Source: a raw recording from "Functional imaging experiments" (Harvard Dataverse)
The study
Two-photon imaging of one mushroom body output neuron type (MBON03, MBON04 or MBON22) in 27 head-fixed adult female Drosophila on an air-supported ball. Each fly has five 5-min trials: alone, before, during, and 1 h and 2 h after a second fly enters. The collection compares activity across social epochs and housing; the alone trial is the control.

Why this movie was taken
One of many recordings, epoch 2 of 5: second fly in a waiting room, out of sight. MBON03 (beta'2mp) neurites express GCaMP6s and tdTomato; the fly is single-housed (inferred from "iso"). Three panels of one field: GCaMP6s (green, calcium); dF/F (black 0 or less, purple, orange, pale yellow 3.5 or more; F0 is each pixel's 20th percentile, dim pixels damped); tdTomato (magenta, calcium-insensitive). Single plane, 0.311 µm/pixel, orientation unknown; 300 frames 1.00 s apart, 0 to 300.6 s from scan start, each the mean of 8 raw frames. Aligned on tdTomato, smoothed, edges filled by reflection; focal drift, deformation and bleaching uncorrected, so changes shared with tdTomato may not be calcium. No timed stimulus; walking not shown. The authors excluded the first minute (possible scan-onset effect).

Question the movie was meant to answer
Does calcium in MBON03 neurites change over the trial, when and where, and does tdTomato change too?

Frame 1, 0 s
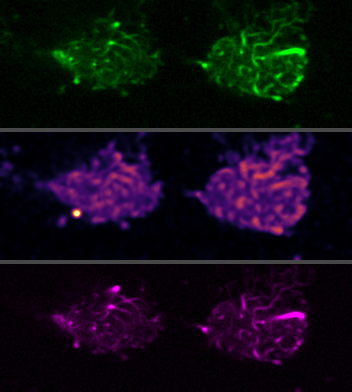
MBON03 gathers the output of Kenyon cells, the mushroom body's intrinsic neurons, in the beta'2mp compartment of the medial lobe. Other work describes it as glutamatergic, with roughly one cell per hemisphere. Its dendrites sum Kenyon cell input, local dopamine neurons can reweight those synapses, and its axon carries the result to neighbouring protocerebrum, where it can bias approach or avoidance. The two dense arbors facing each other across a dark gap are probably the left and right compartments on either side of the midline. The thick process in one arbor is likely a main neurite, and the looser branches beyond that arbor may be axonal.

The trial asks whether ongoing activity changes while a second fly waits out of sight, with no timed stimulus.

At scan onset, both arbors sit above their own low baseline: dF/F is intermediate and widespread, strongest along some branches of the arbor with the thick neurite. This could be real calcium elevation, but it falls within the minute the authors excluded, and one frame cannot separate activity from later bleaching or drift. tdTomato outlines the same branches, so raw GCaMP6s brightness partly reflects neurite thickness and expression. The isolated hot spot beside the other arbor also contains tdTomato, so it may be a neurite that later leaves focus rather than a calcium event.

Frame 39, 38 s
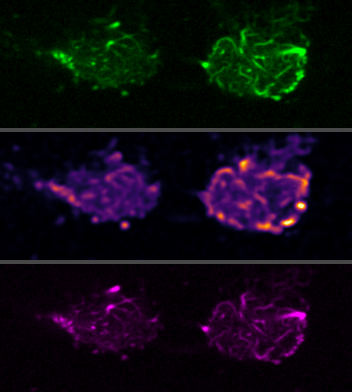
MBON03's GCaMP6s jumps in both arbors within the first second, by about 30 to 40%, stays near its peak for several seconds, then falls until about 19 s, most clearly in the arbor without the thick neurite. tdTomato changes much less at the jump, so calcium probably rises. From 6 to 19 s, however, tdTomato dims by about a tenth while GCaMP6s loses a third or more, so the fall mixes lower calcium with bleaching or a slightly different view. Common Kenyon cell or modulatory drive could explain the bilateral rise, but so could scan onset itself, the reason the authors excluded this minute.

A smaller shared rise follows. In matched views at 30 and 36 s, GCaMP6s gains about 15% in both interiors with tdTomato almost steady.

The bright rim and beads on the thick-neurite arbor are weaker evidence for local calcium. tdTomato brightens in the same beads, the thick neurite's visible length shortens and the branches beyond fade in both markers, so brain motion has probably brought different neurites into the plane. The earlier hot spot also fades in both markers, supporting the focus explanation.

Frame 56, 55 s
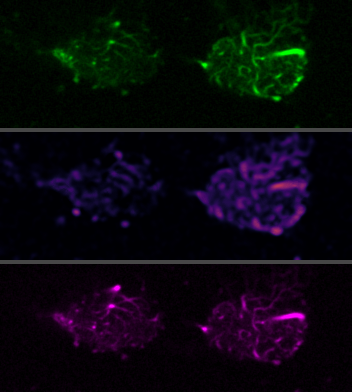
Calcium probably falls in both MBON03 arbors after a raised phase lasting until about 46 s. The best comparison is 46 s with 55 s, when the long thick neurite and the branches beyond it are similarly in view: dF/F is clearly lower in both arbors at 55 s, while tdTomato keeps much the same pattern and brightness. The opposite arbor drops most, already dimming by 49 s. Bleaching is unlikely to act over these few seconds while sparing tdTomato. The bilateral fall, slower than GCaMP6s decay alone would usually require, suggests shared Kenyon cell or modulatory drive weakening, though this still lies in the excluded minute.

The bright rim and beads behave differently. They soften by 46 s, return at 49 to 52 s as the thick neurite shortens in tdTomato, then fade when it lengthens again. This repeated switching points to reversible brain movement rather than steady drift, and it can mask the calcium decline along the rim.

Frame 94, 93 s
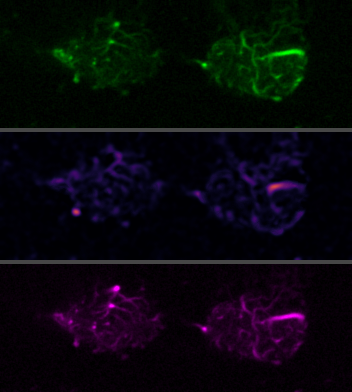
MBON03 calcium rises and falls in both arbors in bouts lasting several seconds, then settles lower by 93 s, now outside the excluded minute. In views with the long thick neurite, GCaMP6s in the opposite arbor's interior climbs about 60% from 55 to 59 s, so the fall at 55 s was a brief dip, not the end of the raised phase. Both interiors then dim to a low state at about 65 to 69 s, are raised again by 75 s and near 82 s, and sink by 93 s. From 74 to 93 s GCaMP6s loses 29% in the opposite arbor and 18% in the other while tdTomato loses 6% or less, so bleaching cannot explain the fall, although the thick neurite's slightly changed curve and weaker outlying branches mean a small focus shift may contribute. Shared fluctuations in Kenyon cell or modulatory input, perhaps linked to behaviour, could explain the bouts, but walking is not shown.

The rim and beads flare at 68, 80 and 87 s as tdTomato again shows the shortened neurite, so most of that contrast is brain movement. Yet the thick-neurite arbor's interior is higher at 80 and 87 s than at 68 s, clearest for the closely matched 87 s view, suggesting some real calcium rise. The hot thick neurite segment at 93 s is not convincing local activity.

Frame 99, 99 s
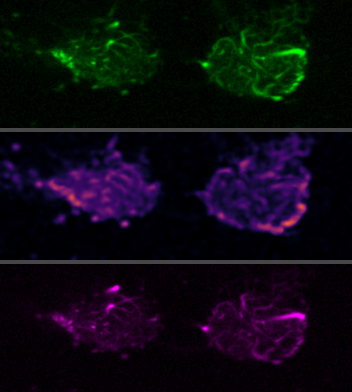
MBON03 calcium rises in both arbors within about 2 s, the clearest activity event so far and outside the excluded minute. The low state at 93 s was only a pause: both interiors stay low through 97 s, then dF/F lifts across them at 98 s and climbs further at 99 s, most strongly in the arbor opposite the thick neurite. Brain movement alternates between two views here, but each has a match: 98 s repeats the 93 s view and 99 s resembles 96 to 97 s. Both comparisons show raised GCaMP6s with little change in tdTomato, so focus is a poor explanation.

A rise spread through both arbors suggests a shared burst of Kenyon cell or modulatory input, though its trigger is unknown. Faint spots beyond the opposite arbor also brighten in GCaMP6s at 99 s, possibly outlying branches joining in. The rim and the opposite arbor's outer edge flared at 96 to 97 s, before the rise, so that contrast is mostly movement.

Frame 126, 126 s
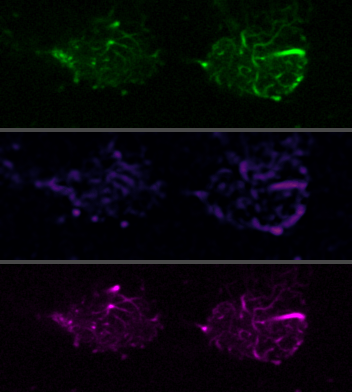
MBON03 calcium stays raised for several seconds, dips unevenly, recovers by 117 s, then falls in both arbors to a low state by 126 s. Views at 103 and 126 s, both with the long thick neurite, show widespread dF/F replaced by sparse signal, while tdTomato changes little. Bleaching cannot explain the recovery that precedes the fall, although a small focus contribution remains possible.

The arbors are not always locked together. At 108 s the opposite arbor has already dimmed while the thick-neurite arbor remains raised, with similar tdTomato in both. Shared Kenyon cell or modulatory drive probably still accounts for the joint recovery and final fall, but side-specific input or local modulation may add to it; slight tilt of the brain could also contribute.

The intense rim spots at 113 s accompany a shortened thick neurite, so they are mainly movement. A thin process spanning the gap appears then in both markers: probably a midline-crossing neurite entering focus, not a calcium event.

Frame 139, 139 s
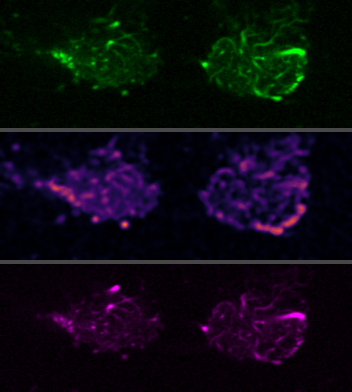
MBON03 stays quiet in both arbors until about 133 s, then calcium builds again over roughly the next 6 s. dF/F sinks a little further through 130 s, lifts across both interiors by 135 s and is widespread by 139 s. The 126 and 135 s views are closely matched in tdTomato, yet GCaMP6s is higher at 135 s, so neither focus nor recovery from bleaching explains the onset. The opposite arbor keeps climbing to 139 s without matching tdTomato brightening, while the thick-neurite arbor changes little after 137 s.

This build-up looks more gradual than the 99 s event, which suggests sustained Kenyon cell or modulatory drive rather than a single abrupt burst; the different time course between arbors may reflect side-specific input or slight tilt.

At 133 s the rim and the opposite arbor's outer edge flare while the interiors remain low and the thick neurite shortens, again indicating movement. Their brightness at 139 s, with the neurite partly shortened, probably mixes movement with the real rise.

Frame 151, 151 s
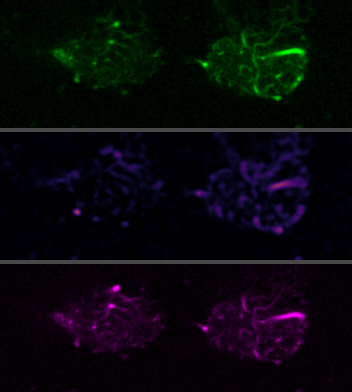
MBON03 calcium stays raised until about 143 s, then falls in both arbors, proportionally more in the one opposite the thick neurite. That arbor peaks near 140 s and is about halfway down by 145 s; the thick-neurite arbor reaches its own halfway point within about a second of that. Movement accompanies this step, but at 149 s the view again resembles 139 s: tdTomato is within about 6%, yet GCaMP6s is 37% lower in the opposite arbor and 14% lower in the other, supporting a real decline on both sides.

The thick-neurite arbor keeps modest dF/F at 151 s while the other is almost quiet. Because its relative changes are also smaller on the way up, most of this contrast need not mean separate input; a slightly slower ending on that side is possible, with tilt adding to it. Faint outlying spots beyond the opposite arbor fade with it in the matched views, supporting the earlier idea that outlying branches share its activity.

The rim and outer-edge flare at 145 to 147 s accompanies a shortened thick neurite, so it is mainly movement. At 151 s, the lengthened neurite's hot segment and the spot below the opposite arbor also have tdTomato counterparts, suggesting focus rather than local calcium.

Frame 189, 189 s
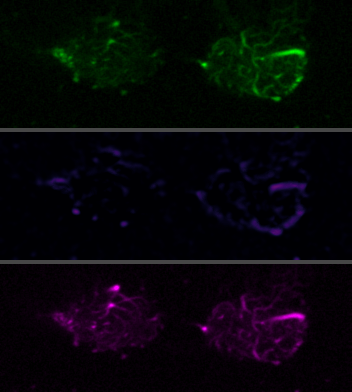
MBON03 is mostly quiet over this interval, with two joint calcium episodes, a small one near 167 s and a larger one near 176 s. The residual activity in the thick-neurite arbor has largely gone by 164 s, although a slight view change contributes there. The brain shifts at 165 s, and at 167 s both interiors are brighter than in the closely matched 153 s view, by about 35% in the opposite arbor and 17% in the other, with tdTomato nearly equal. This small rise has mostly faded by 171 s. The second episode begins near 174 s, and by 176 s dF/F fills both arbors, most strongly the opposite one. Branches beyond the arbors brighten too, though tdTomato also changes there, so their share of the activity is less certain.

By 183 s both interiors are again close to their 157 s level, and at 189 s they are nearly silent. The 176 and 189 s views have similar tdTomato, so the fall is probably real. Episodes of about 5 to 10 s suggest transient shared Kenyon cell or modulatory drive, and the two arbors peak within about a second of each other both times.

The rim flares at 157, 170 and 183 s with each shortened neurite, mainly reflecting movement.

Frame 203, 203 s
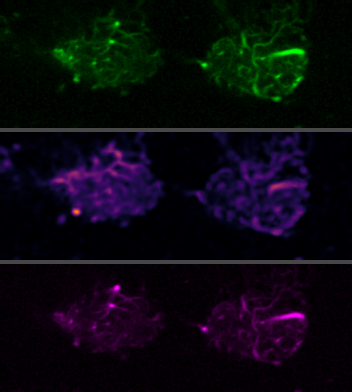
MBON03 calcium rises again in both arbors by 203 s, after staying quiet until at least 194 s. The 189 and 203 s views show nearly the same tdTomato pattern, slightly brighter at 203 s by 2 to 7%, yet GCaMP6s has almost doubled in the opposite arbor's interior and gained nearly half in the thick-neurite arbor. Outlying branches beyond both brighten too, those beyond the opposite arbor without matching tdTomato, so activity probably extends past the dendritic arbors.

The onset is hard to time because the brain shifts strongly at 196 s: the midline-crossing neurite and a differently branched arbor appear in both markers, so the intense edge spots then are not convincing calcium. By 198 to 201 s the opposite arbor looks moderately raised, but only between 201 and 203 s do both interiors fill in. Shared Kenyon cell or modulatory drive could explain this. A bodily movement may have shifted the brain and accompanied that drive, but behaviour is not shown.

The rim flare at 191 to 194 s again accompanies the shortened neurite, with quiet interiors.

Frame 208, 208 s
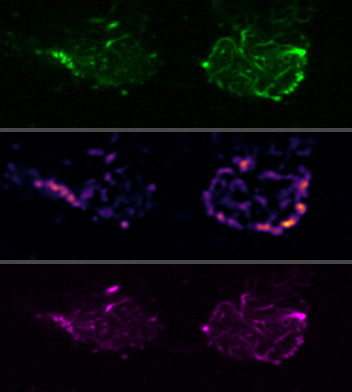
MBON03 calcium falls back in both arbors within about 4 s, ending the episode that had filled them by 203 s. The brain shifts between 203 and 204 s, shortening the thick neurite, yet both interiors still show widespread dF/F in the new view, so the raised state does not depend on one focal plane. From 204 s the opposite arbor's interior dims steadily, most clearly by 206 s, and is sparse by 208 s. The thick-neurite arbor's interior falls alongside it, less completely. tdTomato changes only slightly, so the fall is probably real, although a small further shift around 205 s may contribute.

This nearly joint decay over a few seconds fits shared Kenyon cell or modulatory drive stopping quickly, with GCaMP6s kinetics smoothing the decline. The rim and the opposite arbor's outer edge stay bright as the interiors empty, and tdTomato marks the same beads, so they mainly reflect the view change rather than persistent local calcium.

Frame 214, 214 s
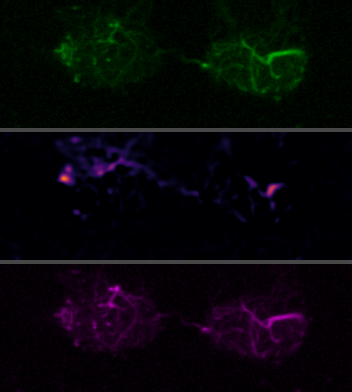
MBON03 settles into a quiet state in both arbors after the 203 s episode, while the brain carries new parts of the neuron into the plane. The opposite arbor's interior is already sparse at 208 to 209 s, and the thick-neurite arbor's interior empties by 213 s. The tdTomato pattern changes little from 208 to 210 s, so the early GCaMP6s dimming probably includes a final calcium decay, but a small shift may help fade the rim. From 211 s the thick neurite lengthens and the rim loses most of its contrast, again mostly movement.

By 214 s the plane shifts further. The thick neurite now joins a branching trunk inside its arbor, and a thin process spans most of the gap in both markers, much as at 196 s. This supports a midline-crossing neurite linking the two sides. The hot trunk segment and outer-edge spot have tdTomato counterparts new to this view, so neither is convincing calcium; the otherwise low interiors suggest that shared drive stays weak.

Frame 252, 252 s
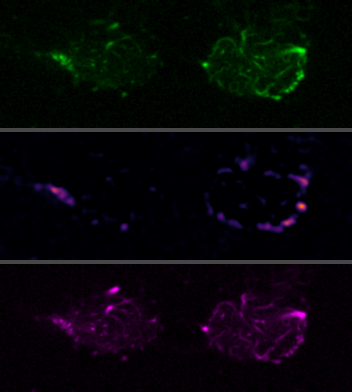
MBON03 stays quiet in both arbors throughout this interval: no interior rise comparable to the 203 s episode appears in any frame from 214 to 252 s. The best evidence is that the 220 and 252 s views broadly match in tdTomato, and both show interiors with little dF/F. At 246 s, with the long thick neurite in view, both arbors are almost silent, as at 189 s. Shared Kenyon cell or modulatory drive therefore seems to stay weak. From 220 to 252 s tdTomato dims by 4 to 8% and GCaMP6s by 9 to 14%, so some bleaching or focus loss probably continues, but far too little to hide an episode that had raised GCaMP6s by half or more.

The bright dF/F instead follows brain movement. Rim spots are strongest at 227 and 233 s, when the thick neurite shrinks to its bright end, while the branching trunk dominates when the 214 s view largely returns at 239 s. At 227 to 233 s a thin process crosses the gap along a different path from that at 214 and 239 s, in both markers, resembling the one at 113 s and suggesting a second crossing neurite or another stretch of the same one.

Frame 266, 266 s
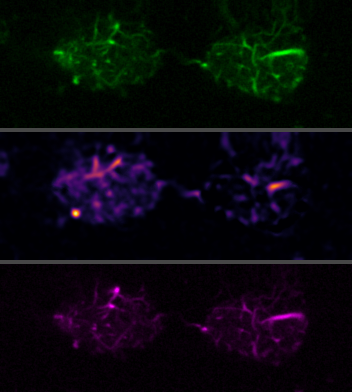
MBON03 ends its long lull with an abrupt calcium rise between 264 and 266 s, proportionally larger in the arbor opposite the thick neurite. Both arbors' interiors stay nearly silent from 252 to 264 s; dF/F then fills the opposite arbor and its upper branches. The 257 and 266 s views nearly match in tdTomato, including the long thick neurite, yet GCaMP6s is about 88% higher in the opposite interior and 35% higher in the other at 266 s, so focus is a poor explanation. The strong late response also shows that bleaching did not cause the lull.

The thick-neurite arbor therefore takes part, with scattered branches and outlying neurites brightening too. The imbalance resembles the joint rises at 99 and 203 s, when its relative gain was also roughly half or less of the other's. A standing difference, such as its higher resting GCaMP6s relative to tdTomato, explains this more simply than extra input to one side, and shared Kenyon cell or modulatory drive is probably returning.

The spot below the opposite arbor is already present in both markers at 257 to 259 s, so focus reveals it; its extra brightness at 266 s probably includes calcium. The thick neurite's hot segment also precedes the rise, so it is mainly a view effect.

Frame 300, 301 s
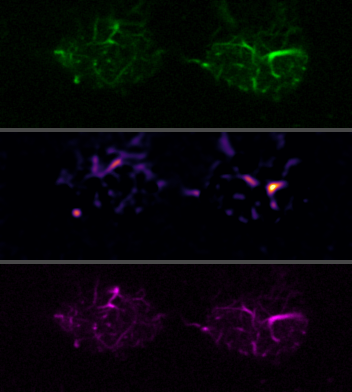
MBON03's late calcium rise peaks in both arbors at about 267 s and dies away by 277 s; further episodes follow near 284 s and, more weakly, 297 s. From 267 to 277 s GCaMP6s falls by about half in the opposite interior while tdTomato barely changes, so the decline is real. The thick-neurite arbor peaks within about a second of it and loses about a fifth, the smaller share it shows in earlier joint events, so a one-sided drive is not needed.

From about 279 s the view shifts, exposing curved branches in both markers. Against the matched 292 s view, GCaMP6s at 284 s is about 75% higher in the opposite arbor and 12% higher in the other. By 295 s the next rise has begun: between the matched 290 and 297 s views the interiors gain about 38% and 23%, with tdTomato within 4%, and are near their 290 s level again by 301 s. The curved branches that stay bright between episodes are mainly a view effect.

MBON03 thus ends the trial quiet after intermittent episodes. Bleaching does run beneath them: tdTomato over the whole field is roughly 40% dimmer than at the start, partly from the changed view. Linking the episodes to the hidden fly requires the alone trial.

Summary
MBON03 sums Kenyon cell input in beta'2mp, where dopamine neurons can reweight those synapses, and carries the result to brain regions that can bias approach or avoidance. Here its two arbors, probably left and right, alternate between raised and quiet calcium with no timed stimulus. GCaMP6s jumps at scan onset and fluctuates during the excluded first minute. Calcium then comes in bouts: raised near 75 and 82 s, low at 93 s, up in both arbors at 98 to 99 s, falling unevenly by 126 s, building from about 133 to 140 s and gone by about 153 s. Short joint episodes follow near 167, 176 and 203 s, then a lull lasts from about 213 to 264 s. Late episodes near 267, 284 and, weakly, 297 s also involve both arbors, and the neurons end quiet. The arbor opposite the thick neurite usually shows the larger relative change. Shared Kenyon cell or modulatory drive is the likely explanation. Its trigger is unknown.

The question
Partly answered. MBON03 calcium does change, in episodes lasting seconds to tens of seconds, through the interiors of both arbors and sometimes outlying branches. tdTomato changes too. Brain movement swaps neurites in the plane and explains most rim, bead, trunk and isolated-spot signals, including those at 214 and 301 s. tdTomato also declines steadily, by about 15% per 100 s in matched views, which fits bleaching. The interior episodes are larger than this and hold in matched views: 97 against 99 s, 126 against 135 s, 176 against 189 s, and 257 against 266 s. The slow decline is different: from 0 to 151 s, in similar views, tdTomato dims by about 30%, so only part of the 55% GCaMP6s fall in the opposite arbor could be calcium. In the same fly's alone trial similarly frequent episodes appear, roughly ten after the first minute as here, so they do not require the hidden fly; one fly cannot exclude a subtler effect.

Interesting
1. The arbors share nearly all episodes within about a second, yet the thick-neurite arbor's relative change is roughly half the other's, here and in the alone trial. This points to a standing difference in resting fluorescence, expression or imaging plane rather than changing input gain. Fairly sure of the proportion, unsure of its cause. Brief departures such as 108 s may still reflect side-specific input. Fast volumetric imaging alongside dopamine sensors would test it.

2. A thin neurite crosses the gap in both markers along two paths (113 and 227 to 233 s; 196, 214 and 239 s). Each MBON03 is known to form its arbor in the opposite hemisphere, with its main axon on that side and a minor axon on its own side (PMC4273437), so these may be primary neurites or minor axons. Whether they help synchronise the sides is a guess. Single-neuron labelling would identify them, and laser cutting would test coupling.

3. Rises tend to follow brain shifts (97 to 99, 165 to 167, 196 to 203 and 264 to 266 s) more often than expected by chance, so a behaviour may move the brain and accompany drive to MBON03. Brain-wide activity rises with walking in other work (PMC10168698). Moderately sure of the timing, weakly of the cause: shifts at 215, 223 and 227 s brought no clear rise, and the link was weaker in the alone trial. Aligning calcium to ball rotation and leg or proboscis video, with volumetric motion correction, would test it.

